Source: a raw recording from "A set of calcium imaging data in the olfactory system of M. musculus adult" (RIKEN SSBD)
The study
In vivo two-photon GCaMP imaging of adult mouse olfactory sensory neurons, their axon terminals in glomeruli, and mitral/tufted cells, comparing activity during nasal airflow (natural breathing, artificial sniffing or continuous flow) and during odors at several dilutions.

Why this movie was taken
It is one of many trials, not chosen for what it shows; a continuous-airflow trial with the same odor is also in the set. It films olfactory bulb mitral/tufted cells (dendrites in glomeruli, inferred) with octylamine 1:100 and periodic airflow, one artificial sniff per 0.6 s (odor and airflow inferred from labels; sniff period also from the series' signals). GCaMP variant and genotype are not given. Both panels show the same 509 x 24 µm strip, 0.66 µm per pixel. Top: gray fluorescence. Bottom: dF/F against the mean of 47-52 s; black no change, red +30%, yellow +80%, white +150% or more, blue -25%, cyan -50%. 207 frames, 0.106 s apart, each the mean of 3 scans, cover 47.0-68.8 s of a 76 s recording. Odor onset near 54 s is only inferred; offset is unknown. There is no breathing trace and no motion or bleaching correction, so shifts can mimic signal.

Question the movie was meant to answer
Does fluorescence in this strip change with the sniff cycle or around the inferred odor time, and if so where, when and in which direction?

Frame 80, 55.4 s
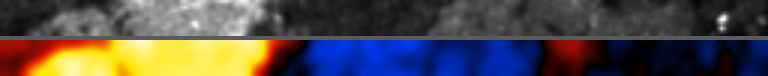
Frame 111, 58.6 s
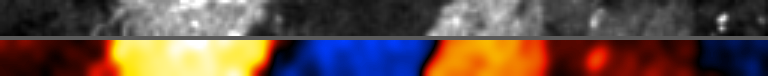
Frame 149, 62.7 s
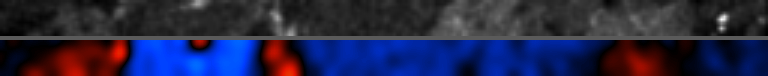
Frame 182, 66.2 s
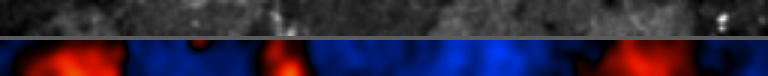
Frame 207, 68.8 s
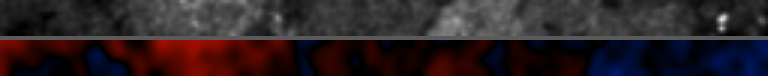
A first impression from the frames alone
Sniff phase of two weakly adapting-out regions reverses after one odor exposure and stays reversed to the end. Before odor both regions rise roughly with the main glomeruli. After about 61 s they are high when the bright glomerulus is low (about 61.9-66.2 s in the trough frames) and near or below their means when the main glomeruli are high (67.5-68.8 s). Both regions had a large first-sniff odor rise that faded. By the notes, the far territory was already leading the bright glomerulus by 0.05-0.08 s during odor while its peaks shrank, and it is below its mean in the later frames at 59.4-60.7 s while the bright glomerulus is still raised. My inference is that the flip is built during odor: the early excitatory part shrinks while sniff-phased inhibition remains, so rebound or disinhibition sets the peak. Persistence for 7 s outlasts GCaMP decay. It would mean that sniff phase in a glomerulus carries recent odor history.

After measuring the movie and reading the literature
Sniff rhythm flips in two glomeruli after odor
In one strip of a mouse's olfactory bulb, two patches that brightened in step with their neighbors at each puff of clean air did the opposite for about seven seconds after an octylamine exposure, in both of the 2 pulsed-air trials examined.

No blank trial, odor sensor or receptor recording was available, so why the effect occurs is untested. What is seen comes from one field, one odor and two pulsed-air trials.

Mitral and tufted cell dendrites in this strip brighten and dim with every artificial sniff of clean air, at first roughly together. I asked whether the small glomerulus A and the far territory E emerge from odor with that rhythm reversed.

They do, in 2 of 2 trials. E peaks about 0.02-0.03 s before the bright glomerulus D in clean air, but 0.26-0.28 s after it once odor has ended, half of the 0.6 s cycle. A ends at the same place, though it moved only a third of a cycle because it lagged before. In 11 of 11 post-odor cycles both run against D; before odor at most 1 of 12 does. The broad, suppressed and middle territories stay in step, so the sniff clock did not move. After odor nearly all of E reverses and 71-81% of A, and no pixel of the others.

Movement is unlikely: the bright spot moves 0.01-0.03 pixel per sniff, and image gradients explain at most 14% of the reversed pattern. Focus is checked only at that spot. Averaging three scans cannot invert one region alone.

The first reader's timing needs amendment. A is already out of phase during odor. E advances by about 0.06 s during odor, but nearly falls silent for about one cycle after odor and returns inverted by about 61.9 s. Gradual build-up during odor is thus only weakly supported for E. The stills also mixed in slow level changes.

Both regions adapted during odor and stay raised afterward. The simplest reading is that clean-air sniffs now reduce activity on a raised background, excitation having weakened and inhibition remaining. That is inference; delayed excitation would look the same. The main rival is lingering octylamine, to which a related study attributes brief post-odor transients. The raised level does decay in continuous airflow, as lingering vapor would. Against it, the reversed rhythm grows in 3 of 4 region-trials and is unresolved in the fourth. The phase is normal at 47 s of the next-numbered trial, so the state recovers if files are in recording order.

The nearest paper I opened shows suppression by clean-air inhalation, but in the passages read no switch in one place after odor; another shows dependence on the preceding sniff's concentration. The seconds-long switch is what remains new. I could not read the likely source paper, which may plot these traces. A longer record with an odor sensor, a blank trial and receptor-terminal imaging would decide between adaptation and residue.

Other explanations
1. Residual octylamine in line or mucosa, giving a low-dose response with its own phase, or diluted by each sniff (about 30%). For: an artificial-inhalation study ascribes transients just after odor to incomplete clearance. A keeps its in-odor phase afterward. The raised level decays in continuous airflow (A from +0.23/+0.29 to +0.10/+0.11, E +0.13 to +0.07), as clearing vapor would. Against: the reversed rhythm does not fade. Its signed slope is more negative with time, i.e. growing, in 3 of 4 region-trials (E -0.010/s [-0.017,-0.007] and -0.006 [-0.010,-0.001]; A in trial 39 -0.017 [-0.029,-0.006]); A in main is unresolved (-0.012 [-0.022,+0.005]). Recovery of receptors could hide a fading odor, so not excluded.

2. Sniff-locked movement or focus (about 5%). Against: bright spot moves 0.01-0.03 px per sniff and its brightness rhythm after odor is 0.014-0.016, versus 0.10-0.24 in A and E; image gradients alone explain 2-14% of the reversed pattern, brightness alone 82-90% in E and 69%/35% in A. For: apparent shifts of 0.06-0.12 px in y and 0.04-0.11 px in x in D, 0.17-0.39 px in y in the process, slow drift of 0.1-0.3 px, and less clean patterns in A. Focus is bounded only at the spot.

3. Slow baseline change read as phase (about 1%): detrended and per-cycle fits reject it.

4. Change of sniff clock (about 1%): C, D, M keep phase.

5. Out-of-focus neighbor light (about 3%): would add in-phase signal. May explain the unflipped corner of A.

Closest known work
Nearest opened: PMC6597857 (passages). Artificial inhalation and two-photon imaging of mitral and tufted cells. Same: phasic suppression by clean-air inhalation. Differs: in the passages read, no region switches from sniff excitation to suppression after odor, and brief post-odor transients are put down to poor clearance. Left as new: the switch within one region, lasting about 7 s.

PMC6397952 (passages): a subset of mitral/tufted cells responds according to the concentration in the preceding sniff. Same: odor history. Differs: spike count across concentration steps, not a seconds-long phase reversal in clean air.

PMC5179112 (passages): stimulating glomeruli shifts respiratory phase of firing, inhibitory sites in inconsistent directions. Differs: during stimulation.

PMC7378796 (passages): diverse sniff-locking of receptor and projection neurons; no post-odor reversal in passages read.

PMC3610170, PMC4672005 (passages): habituating glomerular sniff responses; timing and adaptation. No post-odor reversal in passages read.

PMC3027679 (passages): nasal flow alters bulb activity, 5 s post-stimulus recorded; no reversal in passages read.

PMC4585128 (abstract only): habituation after 30 s odor with reduced input; response size, not phase.

Iwata et al. 2017 (not opened, no PMC text found): likely the source; persistence after odor unchecked.

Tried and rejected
Motion script failed on a library argument, replaced by a gradient-based estimate with injected 0.5 px shifts read as 0.50-0.63. Repeated frames: none in four movies; saturation 0.03-0.05% of pixels.

Averaging and display: averaging 3 scans leaves 5.7 samples per 0.6 s cycle, which blurs the waveform but cannot invert one region and not its neighbor. Gamma is monotonic and I measured the gray panel, not the color panel; smoothing mixes neighbors, which are in phase. The strip is one plane, not a projection. The clip is an excerpt (47.0-68.8 of 76 s), so return to normal phase is not seen.

Measurements against: A's upper bins do not all flip (main x 50 +0.14 s; trial 39 x 50 +0.03, x 95 +0.06), and one weak E bin gives +0.19; other A and E bins give +0.24 to +0.29. During odor A is only partly reversed by place: bins at x 95 lag +0.13 to +0.16 s. A's rhythm there is weak (0.08-0.09 at 58-60.7 s). In continuous airflow weak 1.67 Hz terms appear (C 0.068, noise 0.015; E 0.023, noise 0.008, in Oca_37), so 'no clear rhythm' is not 'none'.

Oca_41 and Oca_36 were not available. Ten searches found no report of the reversal.

